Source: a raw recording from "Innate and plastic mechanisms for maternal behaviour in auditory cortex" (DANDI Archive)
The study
The authors image calcium in excitatory or inhibitory neurons of the auditory cortex of female mice while playing pure tones, recorded pup distress calls, or calls morphed in tempo. They ask how far sensitivity to pup calls is innate and how experience with pups and oxytocin shape it.

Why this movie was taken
It is one of many recordings following mice from the pup-naive baseline, through first pup retrieval, to 24 h later. Mouse NV28 (C57BL/6), a virgin co-housed with a mother and litter and tested for retrieval every 12 h, is at the 24 h stage. Pure tones in half-octave steps were played; sound times are not stored. The single grey panel is in vivo two-photon imaging of inhibitory neurons; a cell brightens as calcium rises with firing. The indicator is not named. The clip covers 59.14 s from the middle of a longer recording (raw frames 852-1085 of 1450, 3.9 per second). A running mean of 3 frames (0.8 s) and slight smoothing blur fast changes; contrast is fixed. Motion and bleaching are uncorrected, so shifts of the tissue or focus can change brightness. Scale and orientation are unknown. The excerpt was not chosen for its content and may be uneventful.

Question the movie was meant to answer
Do inhibitory neurons change their calcium signal while tones are played, and if so, which cells and when?

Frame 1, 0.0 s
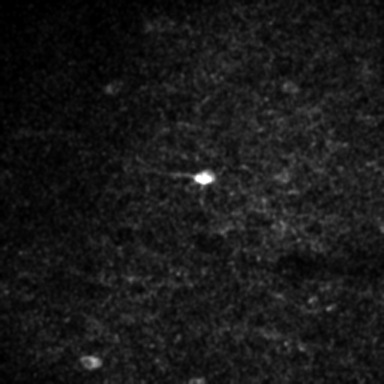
Inhibitory neurons, a minority of cortical neurons, shape how the auditory cortex answers sound. In other work, thalamic input and neighbouring excitatory cells recruit them within tens of milliseconds of a tone, and the GABA they release limits the size, duration and frequency range of the excitatory response. Their spikes open voltage-gated calcium channels, and the indicator reports the calcium that enters, over hundreds of milliseconds or longer. Here half-octave tones ask which of these cells respond in a virgin mouse a day after first retrieving pups, when inhibition may have been reset by experience.

The labelled population is sparse, with a handful of recognisable somata in a faint mesh that is probably their dendrites and axons. One neuron far outshines the rest, filled throughout its soma and along a thin process. It may be firing strongly, but one frame cannot separate that from heavy indicator expression or a chronically calcium-loaded cell, and its saturated soma could hide further rises. A dimmer neuron far from it shows a ring around a dark centre, as expected when indicator stays out of the nucleus. Other somata are barely above the mesh, consistent with low calcium or low expression. Larger dark gaps are probably vessels or unlabelled cell bodies.

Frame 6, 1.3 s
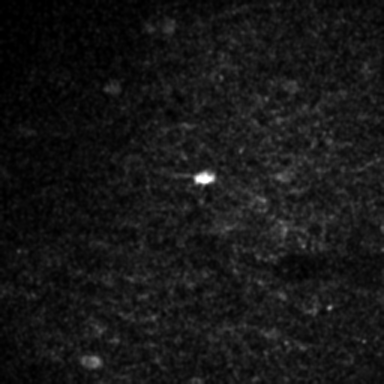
The ring-shaped inhibitory neuron is losing signal, most simply because it is clearing calcium from firing at or before the start of the clip. Measured above its surroundings, its soma holds steady to about 0.5 s and then falls by roughly a third by 1.3 s, while keeping its place and outline. Pumps and buffers, slowed by the indicator, could give a fall at this pace. Its dark centre also fills in as it dims, so the optical section may be sliding a little from the nucleus into the cytoplasm, and a shift of focus could add to the loss.

No other soma shows a comparable change. Over the same second the brightest neuron's thin process weakens and two faint somata far from it become somewhat clearer, as expected from a small axial movement of the brain. The brightest soma stays saturated, so modest changes in its calcium cannot be read. The surrounding mesh dims only slightly, so the network's fine processes are quiet at this point.

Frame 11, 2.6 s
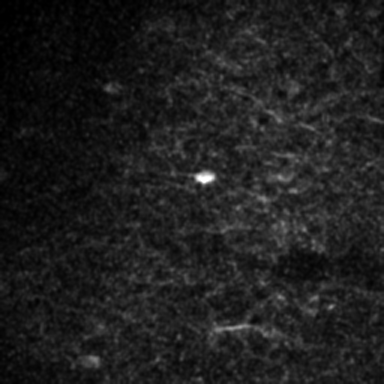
The dendrites and axons of the inhibitory network brighten together, probably because synaptic input and spikes load them with calcium. The mesh starts to rise at about 1.5 s, is roughly half as bright again by 2.0–2.3 s and is already falling by 2.6 s. A branched process, probably a dendrite, rises several-fold along a faint path already present, and processes beyond the brightest neuron appear with it. The vessel-like gap, the dark cell bodies and the known somata keep their places, so the plane has not simply moved to another layer, although some slight axial movement is likely.

A tone is the likely trigger. In another tone recording from this mouse, in a different field, such surges fall on multiples of 20 frames (5.1 s) counted from the start of the recording, and this one falls on the same count. Tone times are not stored, so the link is inferred. In other mice pure tones can also trigger whisking and whole-body twitches (PMC13326863), so part of the surge may be arousal or movement.

The brightest neuron dips at about 2.3 s, through such a movement or through inhibition. The ring-shaped neuron keeps losing signal. No soma yet shows a strong rise.

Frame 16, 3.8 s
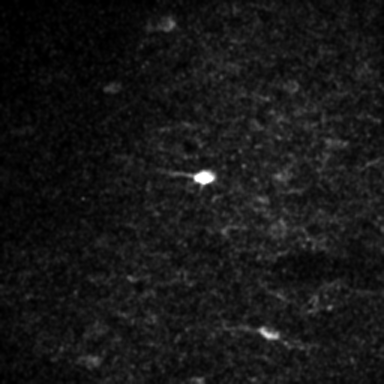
A bipolar inhibitory neuron fires, probably as a delayed response to the input that has just swept the network. Its soma lies at the end of the branched process, which is therefore probably one of its dendrites, with a thinner one leaving the opposite pole. Above its surroundings the soma rises about fourfold between 2.6 and 3.3 s, to a strong rim around a darker nucleus, then begins to fall by 3.8 s. A burst of spikes would load a soma this quickly.

The order is informative: the mesh and the dendrite peak at 2.0–2.3 s and are fading as the soma peaks about a second later. Synaptic input could load the dendrites first and spikes fill the soma after. The lag follows the same count as the surge, so a tone-driven response is likely but not proven.

The brightest neuron recovers from its dip and climbs past its earlier level, and the brighter cell of a faint pair far away rises with it. These two may share a small movement of the plane as well as calcium. Movement explains the bipolar cell poorly, since it brightens much more than any neighbour.

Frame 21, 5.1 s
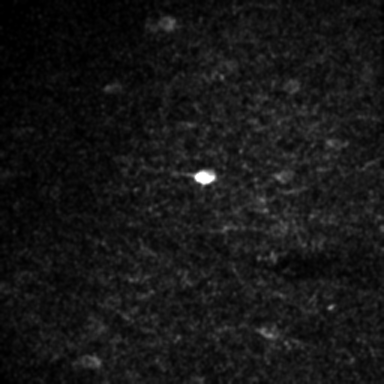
The bipolar inhibitory neuron clears its calcium. Its soma falls smoothly from about 3.6 s, passes half of its peak at about 4.4 s and is only modestly above its earlier level by 5.1 s, its dendrites having faded sooner. Pumps and buffers, slowed by the indicator, would give such a decay after a burst of spikes.

The test set earlier is now largely met, because the surroundings hold still while this cell decays. The mesh is flat, the upper pair's brighter cell and the soma nearest the lower edge keep nearly their brightness, and the brightest neuron reaches its peak at about 4.4 s. Some fine neurites and the length of the brightest neuron's process still change, so slight drift remains, but leaving focus is a poor explanation for one cell's steady fall.

A small soma on the far side of the brightest neuron rises by more than half above its surroundings to a maximum at about 4.6 s and falls back by 5.1 s. It may have fired briefly. It peaks over two seconds after the surge of the mesh, so it is a weaker candidate for a response to the same input.

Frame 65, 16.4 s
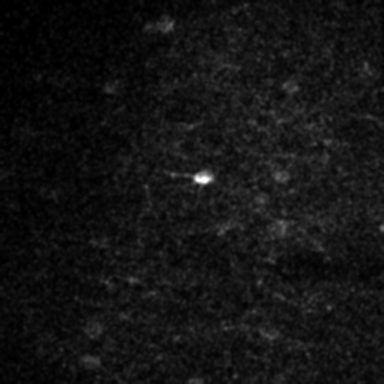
The inhibitory network responds twice more at the same 5.1 s spacing, and different elements take part each time. At 7.4 s the mesh again becomes about half as bright again and the bipolar cell's dendrite lights strongly, yet its soma stays at its resting level. Synaptic input may load the dendrite without driving spikes; in hippocampal interneurons of awake mice, small dendritic calcium transients can occur without the soma (PMC6428725).

At 12.5 s the mesh rises only weakly, but somata respond. One lower soma peaks at 12.5 s, and the bipolar cell and a compact soma or thick process beyond the brightest neuron peak at about 13.3 s, with a smaller rise in a ring-shaped soma nearby. The bipolar cell falls halfway in about half a second and is back near rest by 15 s, in place throughout. If each surge marks a tone, the two tones probably differ in frequency and recruit different cells, though this is a guess.

The brightest neuron dips to about a third of its level just after 7.4 s and again near 12.3 s before rising to a peak at 13.8 s. A cell of the upper pair dips after the first surge too. A small movement evoked by the sound could do this, as could inhibition.

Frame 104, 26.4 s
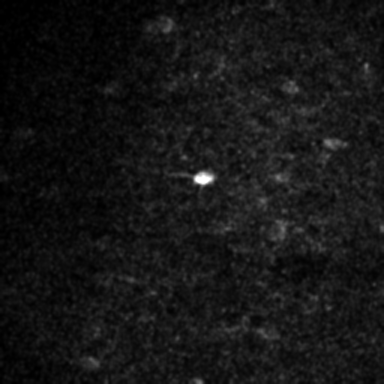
The inhibitory network shows one clear surge in its fine processes, at 22.8 s, on the same 5.1 s count as the earlier ones. Long neurites and the mesh brighten together by about 40% and return to baseline by 23.8 s, as dendrites and axons would if input loaded them briefly. The somata and the vessel-like gap stay in place, so a change of plane alone explains it poorly. The count also has a place at 17.7 s, where the mesh does not rise at all; a tone outside this field's preferred frequencies would do that.

The brightest neuron dips at both places, to less than half its level at 18.2 s and again at 22.8 s. Its dip can therefore occur without any brightening of neurites, and the two are at least partly separate events. A small sound-triggered twitch moving this soma out of the section, or inhibition from other interneurons, could each cause the dips.

Afterwards the brightest neuron climbs above its 16.4 s level to a peak at about 25.6 s. The small soma on the side away from its process also strengthens, to a maximum near 25 s, and the upper pair's brighter cell rises too. Their shared slow rise fits either calcium or a slightly different resting plane.

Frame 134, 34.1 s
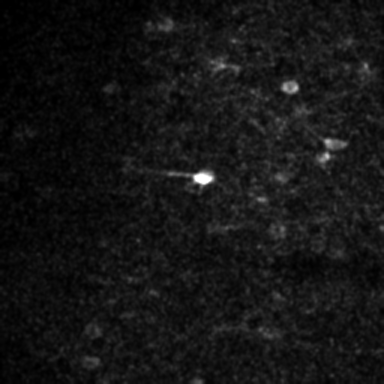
The inhibitory network surges twice more, at 27.9 s and at about 33 s, and the second surge is followed by firing in at least two cells. Each time the mesh becomes 1.6–1.8 times as bright and returns to baseline within about a second, and the bipolar cell's dendrite brightens while its soma hardly does. Both surges keep the 5.1 s count, which favours tone-driven input to the fine processes.

A ring-shaped soma, flat through the surge at 27.9 s, rises about fourfold above its surroundings from 32.3 s to a peak at 33.8 s, with a bright cytoplasmic rim. The compact soma or thick process touching the small soma rises with it, and a branched neurite elsewhere peaks at 34.1 s. These peaks follow the mesh by about a second, as the bipolar soma did earlier. The same input sequence, dendrites first and somata later, is probably at work, but in different cells.

The small soma behaves differently. It nearly vanishes at 28.2 s, climbs slowly to 31.2 s with no surge, dips at 33.0 s and peaks again at 34.1 s. The brightest neuron follows a partly similar course, so shared movement or state may contribute to both.

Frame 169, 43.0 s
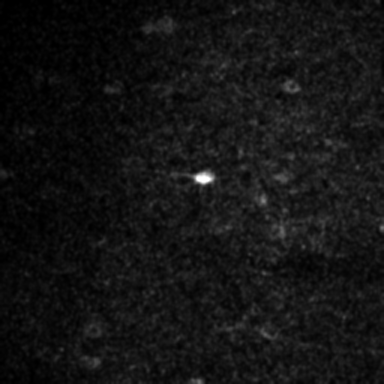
The inhibitory neurons clear the calcium of their last response and then enter a quieter stretch. The ring-shaped soma falls halfway by about 34.4 s and is close to its resting level by 37.6 s, still in place with a thin cytoplasmic rim around a dark nucleus. The touching soma and the branched neurite fall over the next two to three seconds. Pumps and exchangers clearing calcium after spikes would produce these decays, and the cells have not left the plane.

A small rise of the mesh at about 35.6 s is followed by a modest rise in the bipolar soma at 36.6 s, well below its earlier peaks. It falls midway between the places of the 5.1 s count, so it may be spontaneous or follow the animal's movement.

At the next two places on the count, 38.1 and 43.3 s, the mesh changes by less than a tenth and no soma fires clearly. If tones were played then, their frequencies probably drive this field poorly. The small soma and the brighter cell of the upper pair rise slowly together around 41.7 s and fade again by 43.0 s. Far apart yet in step, they fit slow drift of the plane at least as well as firing.

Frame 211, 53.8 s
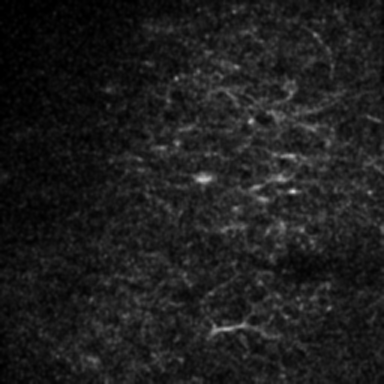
Two strong surges of the fine processes break the quiet, at 48.4 s and 53.5 s, again on the 5.1 s count. In each the mesh reaches about 1.8 times its resting brightness, the strongest of the clip, and many neurites light at once. The bipolar cell's dendrite rises several-fold while its soma hardly changes, so the input probably loads dendrites without making this cell fire. Vessel, dark cell bodies and faint somata keep their places. Tone-driven input, with some sound-triggered arousal or movement, explains this better than two returns to the same deeper or shallower plane.

The brightest neuron dims with both surges, and also at 44.5 s when the mesh is flat, so its dimming does not need a surge. A small movement or inhibition remains possible.

Between the surges the small tapered soma rises slowly from 49 s, peaks at about 51.7 s and falls by 53.0 s, before the second surge develops fully. Its immediate neighbours change little, which favours calcium loading from spikes, but it peaks away from the count and its slow course could include drift. It is not a good candidate for a tone response.

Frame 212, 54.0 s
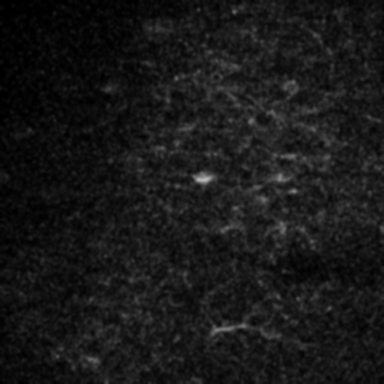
The surge in the inhibitory network is ending, probably as the fine processes clear the calcium they gained half a second ago. Within a quarter of a second the mesh loses more than half of its remaining rise and the neurites around the brightest neuron's neighbours fade together. The earlier surges ended just as quickly, and thin processes, with their large surface for their volume, are expected to clear calcium faster than somata. The speed of the fall therefore does not argue for movement.

The bipolar cell's dendrite dims somewhat less than the mesh, as expected if it was more strongly loaded. A soma that looked like a hook joined to a neurite now reads as a closed ring, probably cytoplasm around a nucleus, as that neurite fades. The brightest neuron has hardly begun to recover, so its dip outlasts the surge; if the tissue were simply sliding back to the plane of the somata, it should return as the neurites leave. No soma shows a convincing firing response.

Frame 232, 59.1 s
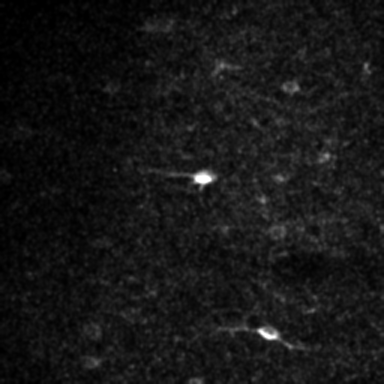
The bipolar inhibitory neuron fires at the end of the clip, its strongest response. Its soma stays near rest until 58.4 s and then rises more than fivefold above its surroundings by 59.1 s, with a bright cytoplasmic rim and both proximal dendrites visible. The rise begins at the next place on the 5.1 s count, 58.6 s, when the mesh gains only about 30%. The compact soma or thick process beyond the brightest neuron and a branched neurite brighten with it, and a ring-shaped soma a little.

This combination, a weak mesh rise with the bipolar cell and the compact soma, repeats what happened at 12.5–13.3 s. The same tone may have been played at both times, which is a guess without the stimulus list. The cell's dendrite was much brighter at 53.5 s, when its soma stayed dark. That brightness therefore probably reflected local input rather than spikes.

Before this, the mesh is back at rest by 54.5 s, but the brightest neuron recovers only between about 55 and 56.6 s and dips briefly again near 58.4 s. Such lag suits a slow recovery from inhibition or a slow settling of the tissue. The clip ends before the bipolar cell's calcium decays.

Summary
Cortical inhibitory neurons release GABA that limits the size, duration and frequency range of sound responses; calcium entering with their spikes, and with input to their dendrites, is what the indicator reports. Here the network's fine processes surge together at 2.3, 7.4, 22.8, 27.9, 33, 48.4 and 53.5 s, becoming 1.4–1.8 times as bright for about a second, with weaker rises at 12.5 and 58.6 s. All fall on one 5.1 s count, and at 17.7, 38.1 and 43.3 s nothing rises. Tone-driven calcium is the likely cause.

Only a few somata fire after particular surges, about a second later. The bipolar neuron peaks at 3.3, 13.3 and at least 59.1 s; a ring-shaped soma peaks at 33.8 s; a compact soma or thick process peaks at 13.3 and 33.8 s and is rising at 59.1 s. A lower soma peaks at 12.5 s, and another is already bright at the start and decays by 4 s. The small tapered soma rises slowly and off the count. The brightest neuron dips near many places on the count, with or without a surge, from movement or inhibition.

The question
Yes, with the tone link inferred. Inhibitory neurons change their calcium signal, in two ways: a brief rise across dendrites and axons at seven of twelve places on the 5.1 s count, weaker at two more, and firing in few somata after some of them. The best cell is the bipolar neuron, which rises four- to fivefold and decays in place. In another tone recording of this mouse, in a different field, the surges fall on the same count of 20 frames from the recording's start; in its pup-call recording no such rhythm appears. Something locked to the tone protocol therefore drives them. Without the stimulus list I cannot assign frequencies, separate sound from sound-triggered arousal or movement, or call any cell unresponsive.

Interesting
1. The bipolar cell's dendrite lights at 7.4, 48.4 and 53.5 s while its soma stays near rest, but the soma fires after the weak surges at 12.5 and 58.6 s. Input may reach the dendrite without spikes; in hippocampal interneurons small dendritic transients can occur without the soma (PMC6428725). The dissociation is fairly certain, the cause is not, and an overlapping neurite of another cell is possible. Faster imaging with a depth stack would test this.

2. The responses at 12.5 and 58.6 s look alike: little mesh, but the bipolar cell and the compact soma together. Perhaps the same tone was played twice and these cells prefer it. Its shape resembles VIP cells, which are bipolar in mouse auditory cortex and there tend to be intensity selective (PMC4460767). Confidence is low for both; stimulus times and post-hoc staining would decide.

3. The brightest neuron's dips follow the 5.1 s count more than chance, but they also occur at 18.2 and 44.5 s without a surge and are partly shared by a distant soma. Pure tones can trigger whisking and body twitches in mice (PMC13326863), which could shift the tissue; inhibition by other interneurons is the alternative. The same neuron was already the brightest in this field before pup exposure and shows no dark nucleus even when unsaturated, so overexpression or poor health is likelier than a recent change in firing. A calcium-independent marker and video would separate these.

